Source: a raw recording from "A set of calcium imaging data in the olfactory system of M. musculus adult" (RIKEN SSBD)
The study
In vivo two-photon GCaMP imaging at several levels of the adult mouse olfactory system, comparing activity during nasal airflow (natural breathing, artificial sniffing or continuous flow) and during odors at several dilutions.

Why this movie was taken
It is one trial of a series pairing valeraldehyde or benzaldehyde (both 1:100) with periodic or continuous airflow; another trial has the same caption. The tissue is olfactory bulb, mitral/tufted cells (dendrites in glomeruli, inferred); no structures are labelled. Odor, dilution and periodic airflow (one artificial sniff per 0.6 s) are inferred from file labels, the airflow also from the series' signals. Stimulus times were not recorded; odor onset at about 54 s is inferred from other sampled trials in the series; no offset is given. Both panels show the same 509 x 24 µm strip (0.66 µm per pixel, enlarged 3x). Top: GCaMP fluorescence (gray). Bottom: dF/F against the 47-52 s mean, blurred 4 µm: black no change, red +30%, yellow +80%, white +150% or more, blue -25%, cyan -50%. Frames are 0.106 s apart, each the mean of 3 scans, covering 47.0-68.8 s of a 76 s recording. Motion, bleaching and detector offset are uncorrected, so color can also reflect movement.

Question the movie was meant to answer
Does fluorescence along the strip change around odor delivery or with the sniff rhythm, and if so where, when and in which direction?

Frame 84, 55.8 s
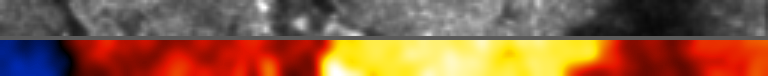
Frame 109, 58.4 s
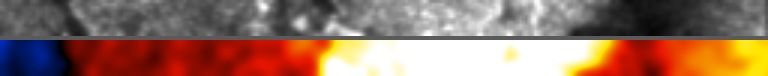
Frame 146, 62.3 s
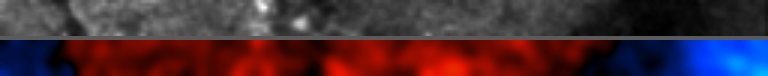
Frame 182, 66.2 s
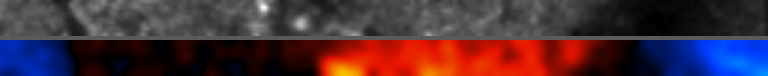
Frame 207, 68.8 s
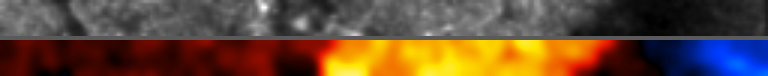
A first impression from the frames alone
Far-end glomerulus turns from odor-excited to a deep undershoot lasting the rest of the movie. Seen: mitral/tufted neuropil that crested near +80 to +110% during odor falls below baseline by about 60.8 s and stays near -21 to -34% for 8 s, creeping back only slightly. Its neighbour meanwhile regains large bursts. It recurs in the three valeraldehyde trials compared, pulsed or continuous, and is nearly absent with benzaldehyde, which argues against bleaching or generic drift. Inference: strong odor drive leaves lasting inhibition, an afterhyperpolarisation or lower tonic firing, while another glomerulus in the same strip shows the opposite after-effect. Low baseline fluorescence and the uncorrected detector offset make the percentage unreliable.

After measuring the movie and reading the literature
Smell-excited glomerulus falls below rest after the smell
In all three valeraldehyde trials from one mouse, a patch of smell-center tissue excited by the odor dropped well below its resting brightness when the odor ended and had not recovered 8 seconds later, and in the two trials with pulsed airflow its earlier airflow rhythm could no longer be detected.

What cannot be tested comes first. These movies hold no structural marker, spikes, sensory-terminal signal, clean-air trial or dose series, so the cause of the effect below is inferred. They show one strip, apparently in one animal.

Seen: neuropil at the far end is strongly excited by valeraldehyde. When the response ends, its fluorescence falls through the resting level and stays low to the end of the excerpt, in 3 of 3 valeraldehyde trials, two with pulsed and one with continuous airflow. The color map reads -29%, easing to -26%; above display black the fall is about half. Benzaldehyde gives no such trough in 0 of 3 trials, but it never excites this glomerulus and suppresses it by up to 19%.

Could processing make this? Each frame averages three scans and the map is blurred by 4 um, which softens the rhythm but cannot produce a sustained fall. The pedestal dilutes it. The gray and color panels agree. The excerpt ends at 68.8 s, so recovery is unknown. A small local focus change is not fully excluded, since registration of the far part weakens as it dims.

The rhythm was the second test. Before odor the far end pulses nearly opposite to its neighbor in 4 of 4 periodic movies. After valeraldehyde a spatial fit finds none of that rhythm in 2 of 2 trials, whereas the same fit recovers it from the pre-odor period (0.89-1.03). This counts against uniform dimming and against a surviving rhythm being cancelled. Two results limit it. After benzaldehyde the rhythm is also reduced, to 0.45 and 0.66, and shifted in phase, without a deep trough. And modulation as a fraction of the mean hardly changes after valeraldehyde, so phase and spatial pattern, not size, carry the argument. Fluctuation under continuous flow fell to 0.32x after valeraldehyde but also to 0.68x after benzaldehyde, one trial each.

Inferred: resting mitral/tufted activity is suppressed after strong excitation (about 75%). The measured neighbor did not trigger it, being near rest at 61-62 s. Leftover odor acting through unseen glomeruli remains possible. Sensory adaptation, intrinsic adaptation and inhibition cannot be separated.

The nearest known paper that I opened, PMC13066794, already reports that odor-excited mouse glomeruli are suppressed after odor for many seconds. The undershoot is therefore a new case of a known kind. The undetectable native airflow rhythm is the part that I did not find in the passages read, on two trials, without a dedicated search, and with the source paper unavailable. Next: clean-air trials, graded dose, longer recordings and imaging of sensory terminals.

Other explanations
1. Leftover valeraldehyde suppressing the far end through other glomeruli or at the receptor (about 20% as main cause, may contribute). For: the remaining far-end pulses follow its odor response at weight 0.07-0.09; benzaldehyde suppresses the far end by up to 19% while exciting the neighbor. Against: the trough is full at 61.2-62.2 s, when the measured neighbor is at only +15, +3, +16%. Unseen glomeruli are not excluded.
2. Motion or focus shift (about 2%). The left part stays registered and the fall repeats in 3 of 3; but far-part correlation falls to 0.87-0.96, so a small local shift is not excluded.
3. Bleaching or drift (under 1%): locked to odor end, absent with benzaldehyde.
4. Blood absorption (about 2%): a fall this large would be unusual (inference), and dimming should keep the rhythm's phase. The preserved fractional modulation is what dimming would give, so phase is the evidence that counts.
5. Pedestal: cannot create the fall; it dilutes the percentage.
6. Cancellation, a surviving native rhythm hidden by an opposite odor-driven one: tested by spatial fit and not supported in 2 of 2. Fit R2 is 0.69 and 0.75; in the early window (61.3-62.6 s) it is only 0.26-0.30, with native weight slightly negative.
7. Spilled light: the residual rises away from the neighbor, so neighbor spill alone fails; spill from tissue beyond the right edge is not excluded.

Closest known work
Nearest, PMC13066794 (opened in passages; iScience 2026). Same: two-photon GCaMP in mouse mitral/tufted glomerular dendrites; post-odor patterns anticorrelated with odor patterns, stated to arise partly from suppression of odor-excited glomeruli, lasting 10 s or more. Differs: awake mice, other odors, population analysis; no airflow-rhythm phase in the passages read. Left as new: the native airflow rhythm of the suppressed glomerulus being undetectable after odor (2 of 2 trials).
PMC8059884 (passages): suppressed mitral/tufted calcium usually goes with less glutamate input; suppression measured up to 0.5 s after odor.
PMC6597857 (passages): inhalation-linked suppression, also in clean air; small post-odor transients attributed to incomplete odor clearance. No long undershoot in passages read.
PMC4585128 (passages): minutes-long reduction of later odor responses, attributed to peripheral adaptation; not about resting level in passages read.
PMC4219419, PMC3610170 (passages), PMC8275716 (keyword search, no match): no post-odor undershoot found in what I read. PMC5960692 (passages; fly): positive responses mostly return to baseline.
PMC4463813 (abstract only): mitral-cell afterhyperpolarisation, a possible mechanism.

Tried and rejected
- Pre-odor drift: rejected; the far end is flat (+1, -1, -2%). Apparent drift in the stills reflects which sniff phase each shows.
- Pedestal as cause: rejected.
- After-bursts of the measured neighbor as trigger: rejected, trough comes first.
- Cancellation of a surviving rhythm: not supported by spatial fit.
- My earlier statement that neighboring patches do not dim: too wide. The large neighbor does not, but the dim zone does, graded toward the far end, and the far-left glomerulus is down 1 to 8%.
- My earlier use of reduced amplitude as evidence: withdrawn; fractional modulation is nearly kept and benzaldehyde also halves the amplitude.
- First reader's benzaldehyde control: useful against drift, but benzaldehyde never excites this glomerulus, so it cannot test inhibition.
- Literature search on post-odor change of sniff phase: not run, limit reached.

